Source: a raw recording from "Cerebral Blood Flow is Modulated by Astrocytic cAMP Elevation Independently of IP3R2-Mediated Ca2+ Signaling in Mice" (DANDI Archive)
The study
The authors ask whether raising cAMP in mouse cortical astrocytes changes blood vessel diameter, and whether that needs calcium release through the IP3 receptor type 2. They express bPAC, a bacterial enzyme that makes cAMP under blue light, in astrocytes and image cAMP, calcium or labelled plasma, mostly through thinned skull.

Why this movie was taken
It is one of many recordings, from the control group compared with bPAC mice, and was not chosen for what it shows. Awake female C57BL/6J mouse, 10 weeks; somatosensory cortex from above, one-photon macroscope. A red astrocytic calcium indicator brightens as calcium rises; vessels are dark and single cells are not resolved. Left: fluorescence, fixed contrast. Right: smoothed change from the first 14 s (mid-grey none, white brighter, black dimmer; -25.2% to +25.2%). Blue light is on from 14.2 to 15.2 s; its leak into the camera makes an even flash. Clip 0 to 89.4 s, 150 frames about 0.6 s apart, each averaging 3 raw frames (5 Hz), an excerpt of a longer recording. Blood volume, movement and bleaching also change brightness; motion and bleaching are uncorrected. Scale not recorded; orientation may be rotated or mirrored.

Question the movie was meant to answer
In a control mouse, does the astrocyte calcium signal change around or after a blue-light pulse, and if so where and when?

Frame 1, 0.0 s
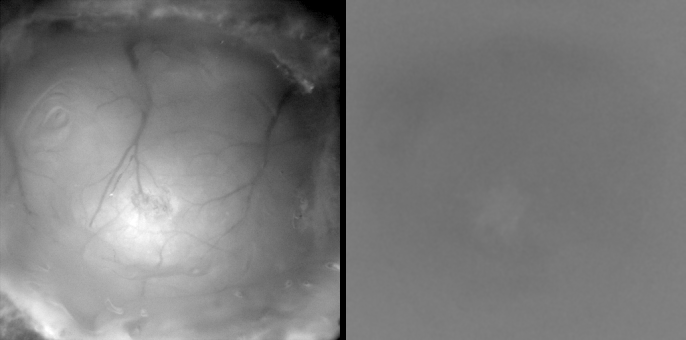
Astrocytes tile this patch of somatosensory cortex, each wrapping synapses with fine processes and nearby vessels with endfeet. In other work, their calcium rises when IP3 opens IP3R2 channels on the endoplasmic reticulum, and in awake mice noradrenaline released during arousal or movement can drive this across many astrocytes within seconds. The indicator reports such rises as a population signal, strongest here around one focus near the tips of the branching pial vessels, probably where expression is densest. Blood absorbs light, so the surface vessels stand out dark, and dilation could dim the tissue without any calcium change.

The experiment will give blue light at 14.2 s. With bPAC, astrocytes would make cAMP; this control animal should lack that enzyme, so the pulse tests whether light itself, or spontaneous activity around it, moves calcium.

At present the astrocytes appear quiet: no wave or bright event stands out. Most of the cortex sits slightly below its own 14 s average, while a patch at and beside the bright focus lies closer to it. The signal must therefore be higher at some later point before the pulse, perhaps through a modest spontaneous calcium rise, though blood volume or movement could produce so small an offset.

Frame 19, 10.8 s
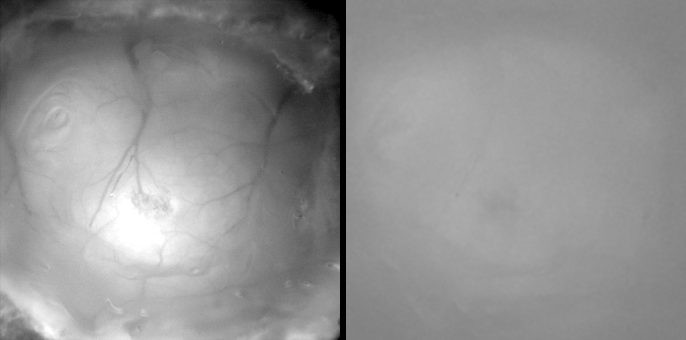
Astrocytes across most of the exposed cortex have probably raised their calcium together, over 3 s before the blue pulse, so light cannot be the cause. They stayed quiet below their average until about 9.0 s, then brightened within 1.8 s to several percent above it. The rise appears nearly everywhere at once with no visible travelling front, which fits a shared trigger better than slow spread between neighbouring cells. Noradrenaline released as the mouse became aroused or moved is a likely cause, acting through IP3, but behaviour is not shown.

The vessels hold their positions, so gross movement is unlikely. Lower blood volume could add brightness, and the cranial rim and the mottled spot at the vessel tips rise less, which argues against a uniform lamp change.

That spot is the patch I took earlier for the bright focus: it sat closer to its average because its signal varies less, perhaps from poor expression or altered tissue. This surge also lifts the baseline average, explaining the earlier negative offset.

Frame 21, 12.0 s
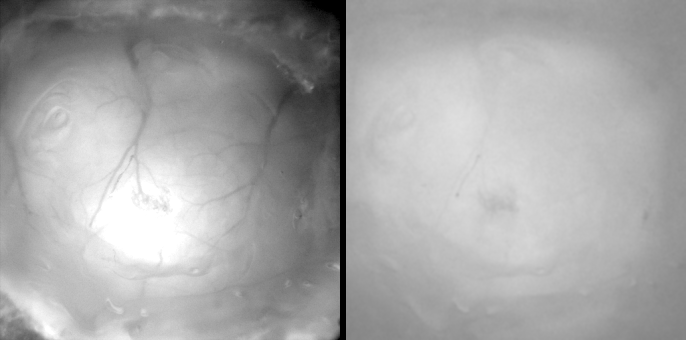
The astrocytes' shared calcium rise is still building, though it is beginning to slow, and no plateau is visible. Indicator signal over the exposed cortex climbs from roughly 6% to about 14% above average within 1.2 s, in steps that shrink from about 4.6 to 3.2 points, still over 2 s before the blue pulse. Such a steep climb probably means that many astrocytes are releasing stored calcium together. Falling blood volume now looks too weak to explain most of it: in other work, a calcium-insensitive protein in cortex brightened by only about 1% at the start of running (PMC12119086).

The increase is broad, strongest in cortex between the ring-mark and the main pial vessel, where it passes 17%, and weaker toward the cranial rim. No front crosses the tissue, which keeps a common arousal-type input, such as noradrenaline, the likelier driver.

One short segment of a pial branch now lags behind its surroundings. It could be an arteriole dilating and absorbing more light, but no widening is evident, and non-fluorescent reflection along it could equally dilute the change. The mottled spot lags too, by nearly 3 points, supporting its weaker responsiveness.

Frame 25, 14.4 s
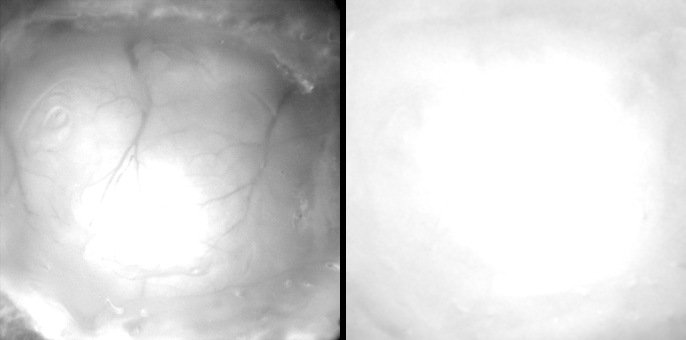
The astrocytes' shared calcium rise reached a plateau just before the blue light came on. Their signal kept climbing from about 15% to roughly 20% above average by 13.2 s, then barely changed to 13.8 s. The cells are probably now pumping calcium back into the endoplasmic reticulum and out across the membrane about as fast as it is released, although a saturating indicator could also flatten the curve. The gain remains broad, strongest beside the main pial vessel and around the bright focus, still without a travelling front.

The jump at 14.4 s is the blue light leaking into the camera: the cranial rim and the weakly responsive mottled spot brighten too, so calcium cannot be read here.

The pulse therefore lands on the crest of a surge that started about 5 s earlier. A later decline could simply be natural recovery, and partly emptied stores or desensitised IP3 receptors could mask any response to light.

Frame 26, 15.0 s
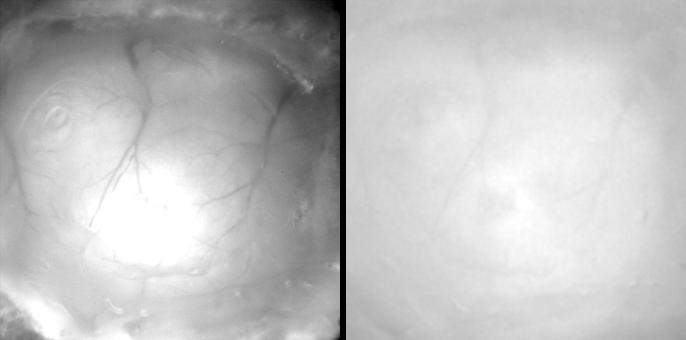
The astrocytes' calcium surge probably persists through the pulse, but this interval cannot show whether light changed it. The steep drop since 14.4 s reaches the cranial rim as well as the cortex, so it is mainly the camera leak fading rather than astrocytes clearing calcium. The rim still sits well above average, which suggests some leak remains, so the exposed cortex's roughly 20% gain cannot all be assigned to calcium.

The spatial pattern is returning: the gain is strongest around the bright focus and across central cortex, while the mottled spot at the vessel tips again lags.

The main pial vessel, its branches and the neighbouring vessel now lag as thin lines, extending the single-segment lag noted at 12.0 s. Vessel lumens hold no astrocytes, so a weaker gain is expected there. Extra blood from dilation could add to it, perhaps during arousal, but no widening is evident and residual leak complicates the comparison.

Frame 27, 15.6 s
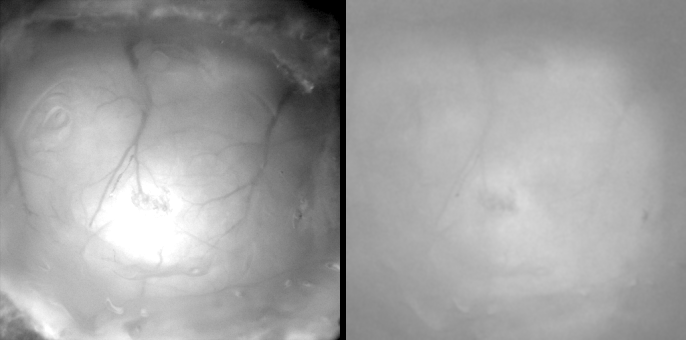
With the pulse over and the rim back to about 3% above its average, the astrocytes can be read again: their calcium is still raised but is past its peak. The exposed cortex sits roughly 8-13% above average, against about 18-20% at 13.8 s. Most of the drop since 15.0 s is the camera leak ending, but the shortfall from the pre-pulse plateau is probably real decline, as pumps return calcium to the endoplasmic reticulum and release slackens. Growing blood volume after arousal could also dim the tissue; the pial vessels stay strongly contrasted but show no clear widening.

The light has added no obvious second rise, as expected without bPAC, though a small or delayed effect could hide in this decline.

The remaining gain covers the same cortex as the pre-pulse surge and drops off at the rim, but recovery is already uneven. Astrocytes on the ring-marked side, which had gained most beside the main pial vessel, have now fallen to the level of the cortex across it or below. No travelling front is visible. The mottled spot still lags slightly, supporting weaker responsiveness there.

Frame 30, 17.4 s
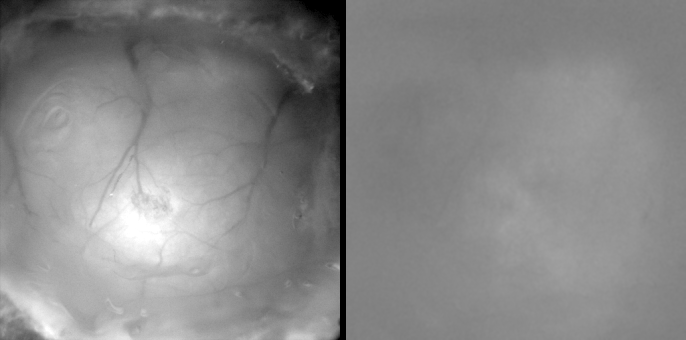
The astrocytes are now clearing their calcium quickly, and most of the shared surge is gone about 2 s after the pulse. Cortical signal falls steadily from about 11% above average to 2-3%, with the camera leak already largely over. Pumps are probably returning calcium to the endoplasmic reticulum faster than the weakening IP3 signal releases it.

Recovery remains uneven: cortex on the ring-marked side of the main pial vessel returns to about baseline first, while cortex across the vessel and around the bright focus stays roughly 4% raised. The gradient is shallow and shows no clear front.

The mottled spot's lag disappears along with the surge, as weaker responsiveness predicts. The main and neighbouring vessels behave differently: they have lost only part of their extra darkness and are clearly darker against the tissue than they were at the same tissue brightness on the way up. That lag fits extra blood in the vessels during recovery, which would deepen the dimming and make calcium clearance look faster, although no vessel measurably widens.

No second rise follows the light. Whether light hastened the decline cannot be judged from this single event.

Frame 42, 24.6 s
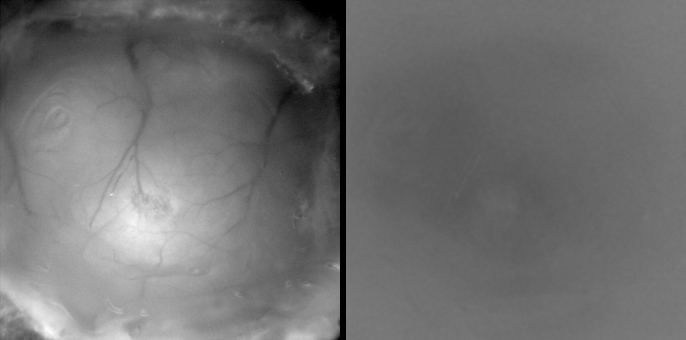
The astrocytes have finished the shared calcium surge and settled near their quiet state. Cortical signal falls from a few percent above average to about 4-5% below by 19.8-21 s, which is its level before the surge. It then wobbles, regaining about 1% by 22.2 s and slipping to 5-6% below by 24.6 s. The fast return fits pumps removing most of the released calcium and then balancing a resting leak. The negative value does not itself mean that calcium fell below rest, because the surge inflated the reference average. The wobble reaches the cranial rim too, so slow changes in blood volume or small movements are likelier causes than calcium.

Cortex on the ring-marked side dropped first and stays about 3% below the cortex across the main vessel, close to the difference it had before the surge; the uneven recovery has mostly restored a resting pattern.

The extra darkness of the main and neighbouring vessels has gone, so any dilation was transient. The mottled spot and thin segments of a pial branch now look less dim than their surroundings, reversing their earlier lag, as expected of weakly responsive areas.

No delayed calcium rise is visible through more than 9 s after the pulse, although refractory astrocytes could still mask a weak response.

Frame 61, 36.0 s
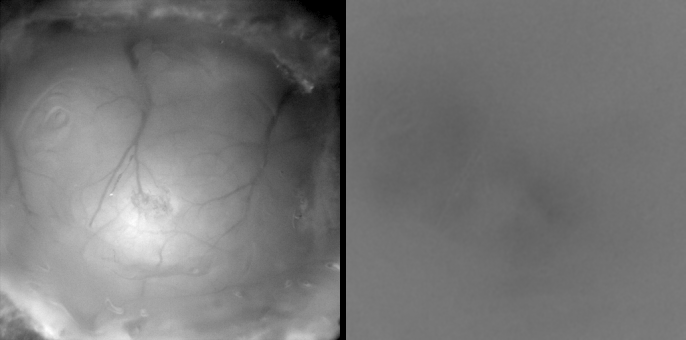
The astrocytes remain quiet as a population, now nearly 21 s after the pulse, with no second shared surge and no delayed response to light. Cortical signal recovers by only about a percent, to roughly 3-4% below average in most places and about 6% below on the ring-marked side. A slow refilling of calcium stores or a fall in blood volume could do this. Bleaching alone could not, because it only dims the tissue.

Underneath this calm the cortex becomes less uniform. Tissue on the ring-marked side of the main pial vessel stays dimmest, while a small patch beside the mottled spot, on its far side, gradually stands out from about 27 s and is clear by 34-36 s. The patch hardly dims itself; it fails to share the recovery of its surroundings and ends about 1.3% behind them. Extra blood in local microvessels, or astrocytes there resting at lower calcium, could hold it back; one signal cannot separate these.

The pial branch still shows thin, less-dim lines without visible widening, and the tissue has drifted very slightly since the start, which helps explain them. The mottled spot stands out less at its margins, though its core remains about 1% less dim.

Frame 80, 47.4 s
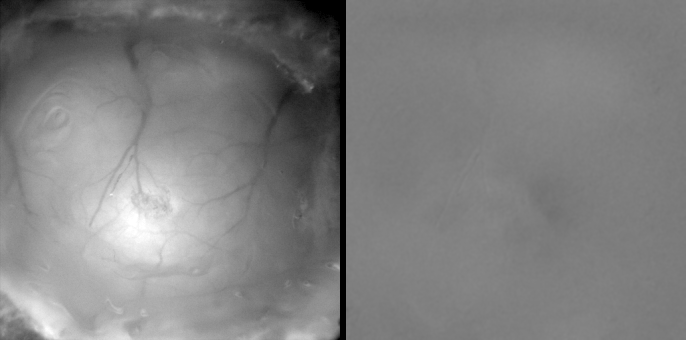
The astrocytes are leaving their quiet state: calcium is probably rising slightly across the cortex, about 30 s after the pulse. Their signal stays near 4% below average until about 43.8 s, then climbs to roughly baseline by 47.4 s. Cortex across the main pial vessel from the ring-mark leads slightly and is just above average, while the ring-marked side catches up and loses about half of its earlier deficit. No sharp front is visible. Renewed arousal and noradrenaline could drive this. Falling blood volume could also brighten tissue this much, but the main and neighbouring pial vessels become slightly darker against it, as they do when the astrocytes brighten, which does not suggest that blood is leaving them. The long delay makes a direct effect of light unlikely.

The small patch beside the mottled spot stays dimmer by the same amount, so its local difference outlasts the quiet phase.

Thin, less-dim lines persist along the pial branch even as the surrounding tissue nears baseline. The tissue has gradually shifted by a very small distance, which explains such edges; vessel narrowing is not supported.

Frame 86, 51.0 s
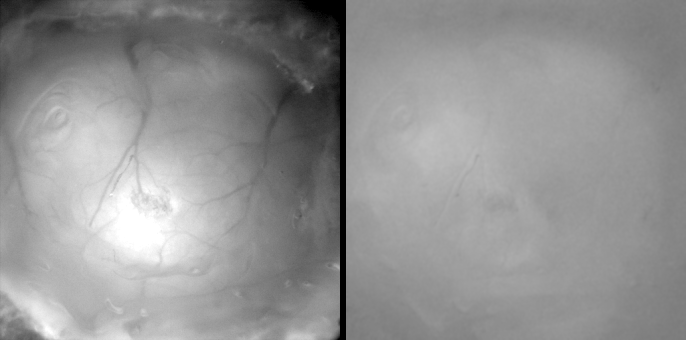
The astrocytes now start a second shared calcium surge, about 35 s after the pulse. The small rise at 47.4 s was not its steep phase: it stalled and slipped back to roughly 1-2% below average by 49.2 s. The pial vessels kept their slightly raised contrast through that dip, so a brief loss of blood does not explain the rise well, and a weak calcium response is possible. From 49.8 s the signal climbs steeply to roughly 7% above average across the exposed cortex by 51.0 s, a pace close to the pre-pulse surge and probably again store release driven by arousal and noradrenaline. A similar surge before any light makes spontaneous activity likelier than a delayed light effect.

Cortex between the ring-mark and the main pial vessel leads, reaching about 11%, although it had been the dimmest when quiet; astrocytes there may receive stronger input. Its lead is less than one sampling interval, so no travelling front can be followed.

The mottled spot lags again, as a weakly responsive area should. Paired bright and dark lines along the pial branch fit a slight tissue shift better than vessel narrowing.

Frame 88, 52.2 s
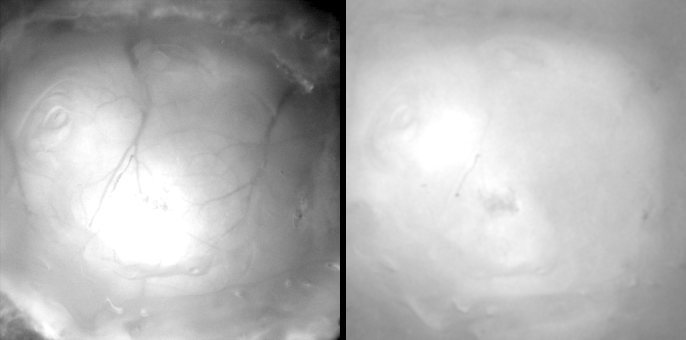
The astrocytes' second shared surge is still climbing steeply and now matches the first in size, but it has stopped accelerating. Their signal rises from about 7% to 13-14% and then nearly 19% above average across most of the exposed cortex, in steps of roughly 6.4 and 5.4 points. Release through IP3 receptors is probably still outrunning the pumps, with calcium itself promoting further release, while clearance begins to catch up; a saturating indicator could flatten the climb in the same way. Such a steep, large gain makes falling blood volume an unlikely main cause.

Astrocytes between the ring-mark and the main pial vessel keep their lead and pass 25%, the display limit. The patch seems to enlarge, but clipping of a graded rise would look the same, so this is not evidence of a spreading wave. Local input or receptor density may be higher there.

The mottled spot lags further behind. The same pial branch segment that lagged in the first surge does so again, which favours unresponsive reflected light over new dilation. Stores have evidently recovered enough to support a full second surge.

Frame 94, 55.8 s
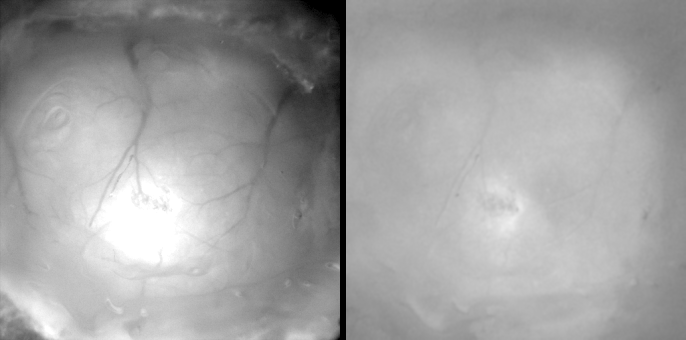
The astrocytes' second shared surge peaks and starts to recover. Their signal reaches roughly 21-23% above average across much of the cortex at 52.8-54.0 s, then falls faster and faster to about 12% by 55.8 s, probably as IP3-driven release weakens and pumps take over.

Timing differs by place. Astrocytes between the ring-mark and the main pial vessel, which led the rise, blend back into their surroundings by about 55 s. Those around the mottled spot pass the display limit later and stay raised longest, fading in place. Different local receptor, input or pump levels could explain this, as no front links the two areas.

The main pial vessel and its neighbour look darkest against the tissue near 55 s, one to two seconds after the astrocyte peak, and stay darker than they were at the same tissue brightness on the way up. Weak responsiveness alone should make them stand out most at the peak, so extra blood probably contributes and could make calcium clearance look faster. The vessels do not measurably widen, so dilation is not shown directly. In other work, arousal dilates vessels within seconds, so the overlap does not show that astrocytes caused it.

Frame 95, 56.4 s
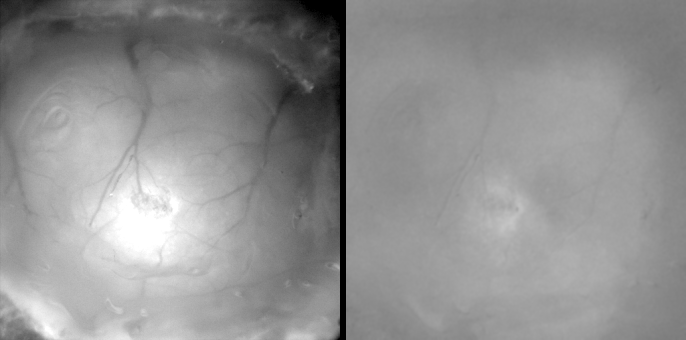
The astrocytes are now in the steep part of recovery, and about half of the gain that remained at 55.8 s disappears in one 0.6 s step. Cortical signal drops from about 12% to roughly 6% above average, at least as fast as after the first surge. Since that decline followed the blue pulse and this one did not, rapid recovery does not need light. Pumps are probably outrunning the fading IP3-driven release, with extra blood possibly adding to the dimming.

Recovery remains uneven. Astrocytes around the mottled spot also decline but stay highest, near 9-12%, while the ring-marked side, despite leading the rise, is among the lower areas. The patch beyond the spot is still dimmer than its surroundings by about the same 1-2% as in the quiet phase, which suggests a lasting local offset rather than a weaker calcium response.

The main and neighbouring vessel lines weaken only slightly while the tissue loses half of its gain. Extra blood therefore remains a plausible part of the contrast, even though no vessel widens; the finer branch lines may also reflect weaker responsiveness or a slight tissue shift.

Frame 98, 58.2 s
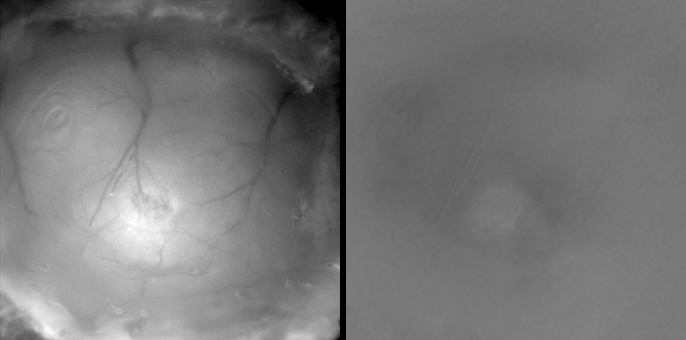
The astrocytes have nearly completed their second recovery, with population calcium returning to about its quiet level some 5 s after the peak. Cortical signal drops from roughly 6% above average to 2% by 57.0 s, passes the average by 57.6 s and reaches about 4% below by 58.2 s. The steps shrink, as expected if pumps remove most of the released calcium and the cells near rest. This course resembles the recovery after the pulse, so it again needs no light.

Cortex on the ring-marked side is among the lowest again, while tissue in and around the mottled spot remains a few percent higher. Lingering calcium may contribute, but weak responsiveness would also leave the spot less dim as its surroundings fall below average. The dim patch beyond it persists.

The pial branch turns less dim than its surroundings, as weak responsiveness and a slight tissue shift predict. The main vessel and its neighbour lose most of their extra darkness but are still a little darker against the tissue than at rest, although the tissue itself is already below average. Weak responsiveness should have made them paler, so some extra blood probably lingers in them.

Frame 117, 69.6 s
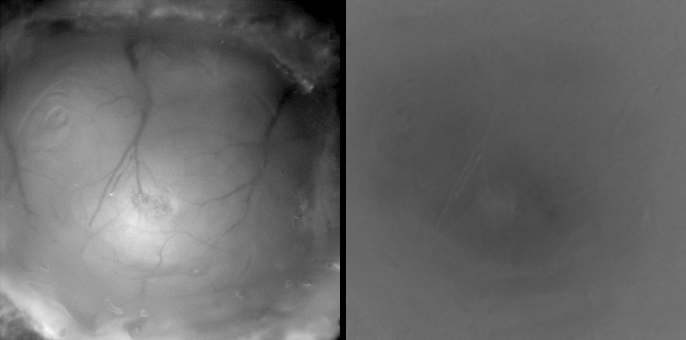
The astrocytes finish clearing their second surge and then stay quiet. Their signal keeps slipping from about 4% to 8-9% below average by roughly 62-64 s, recovers to 7% by about 67 s and sinks back to 8%. The 58.2 s level was therefore not the endpoint, and the new quiet level lies a few percent below the earlier one.

True calcium undershoot is possible, if pumps keep working after IP3 signalling stops. Extra microvascular blood could also contribute, but the visible pial vessels have returned to their resting contrast by about 62 s and show no widening. The cranial rim dims and follows the slow swing too, so a general light, movement or blood-volume change probably explains part of both. The quiet level did not fall after the first surge, so steady bleaching alone does not explain this step.

The raised zone around the mottled spot shrinks to the spot itself by about 62 s. Astrocytes around it were probably still clearing calcium, whereas the spot stays less dim because it responds weakly. The dim patch beyond it merges into a broader dim area around the bright focus.

No third surge or late response to the light appears.

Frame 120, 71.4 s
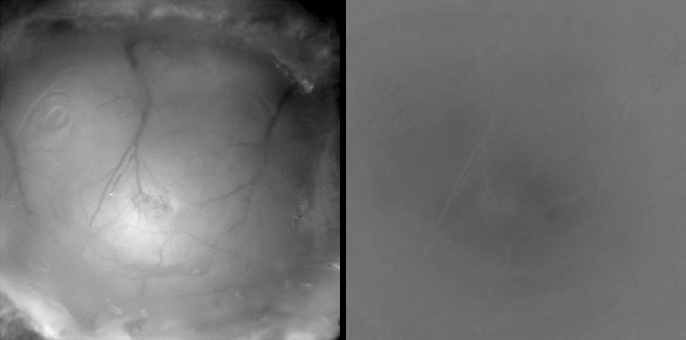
Calcium may be starting to rise again in astrocytes across much of the cortex, about 56 s after the pulse, though the change is too small to call a third surge. Their signal holds near its low plateau until 70.2 s, edges up by 70.8 s, then gains a further 2% or so by 71.4 s, leaving most cortex still several percent below average. A renewed arousal input could begin this way, but so did the small rise at 47.4 s, which stalled.

The areas toward the cranial rim lighten as well, so falling blood volume or a general light change could explain much of it. Cortex on the ring-marked side and around the bright focus remains dimmest, which suggests that astrocytes there are still near rest or that extra microvascular blood is slow to drain.

The pial branches, and now faintly the neighbouring vessel, stand out as less-dim lines. No vessel visibly narrows, so weak responsiveness or a slight tissue shift remains likelier than constriction.

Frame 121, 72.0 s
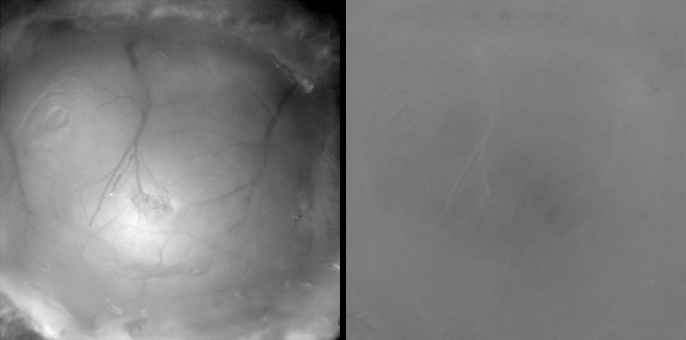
The astrocytes' signal is now climbing faster, so a third shared calcium rise looks more likely than at 71.4 s, though it is not yet secure. Most of the exposed cortex gains nearly 4% in this 0.6 s step, more than in the previous one, and reaches about 1-4% below average. That acceleration resembles the start of the earlier surges and would fit renewed arousal driving store release through IP3.

Tissue toward the cranial rim lightens by 2-3%, only a little less than central cortex, so part of this step is probably not calcium. The ring-marked side nearly catches up, leaving the cortex beside the mottled spot dimmest, so astrocytes there may be responding later or extra blood may be lingering.

The less-dim lines now extend up the main pial vessel and along its neighbour, which lose about 6-8% of their normal contrast although weak responsiveness should make them darken as the tissue recovers. A brief loss of blood from these vessels could cause this and brighten the rim too, but no clear narrowing is evident. A small change in focus as the mouse moves is also possible; the tissue does not jump sideways.

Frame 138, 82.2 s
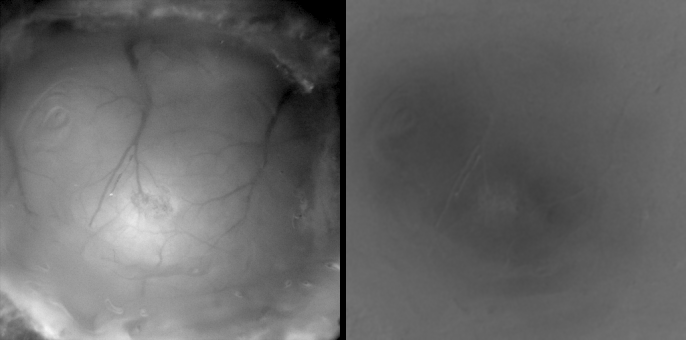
The astrocytes do produce a third shared calcium rise, but a weaker and shorter one, followed by a deeper dimming. Cortical signal reaches about 5% above average near 73.8-74.4 s and about 8% on the ring-marked side, then falls below average by 76.8 s. Because it started from a lower quiet level, its climb of roughly 14 points is about 60% of the earlier surges, larger than the peak value suggests. Arousal input was probably weaker, or stores and IP3 receptors had only partly recovered. Its speed and layout fit the earlier surges: the ring-marked side is strongest, then among the first to drop, while the mottled spot lags. The main vessel and its neighbour are again darkest on the way down, fitting extra blood that arrives late.

From about 77 s a slower phase takes over, reaching 10-12% below average on the ring-marked side and around the bright focus, and less elsewhere. Vessel contrast is back near rest by about 78 s while the tissue keeps dimming, so blood in the visible vessels does not explain it; microvascular blood and calcium falling below its earlier level both remain possible, and bleaching should be slower and smoother. The mottled spot again dims less, and no pial vessel visibly widens.

Recurrence before and long after the pulse favours spontaneous activity over light.

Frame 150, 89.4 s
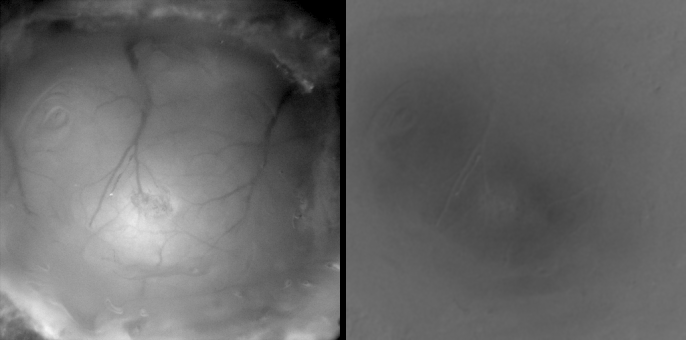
The astrocytes produce no fourth surge before the clip ends, and the signal makes only a shallow, slow swing. Cortex on the ring-marked side and around the bright focus recovers by roughly 3% until about 86 s, then sinks back to 10-11% below average by 88.8-89.4 s. Bleaching cannot reverse, so it does not explain the swing, though it may contribute to the lower quiet levels after the second and third surges (about 8% then 9% below on average, against 4-5% before and after the first). The swing lasts 6-7 s from trough to trough, within the range of slow vessel oscillations studied in awake mouse cortex (PMC12361817), so microvascular blood volume is one candidate. The pial vessels, however, first become slightly paler and then darken after the tissue brightens, the order seen around the surges, so a small calcium fluctuation remains as possible. No vessel visibly changes width. The pial branch lines and the less-dim mottled spot persist, as expected of weakly responsive areas after slight drift.

Across the clip, astrocytes surged before the pulse and again about 35 and 57 s after it, with no time-locked rise. Spontaneous arousal-type activity fits best, although the pulse landed on a surge, so one trial cannot exclude a small light effect.

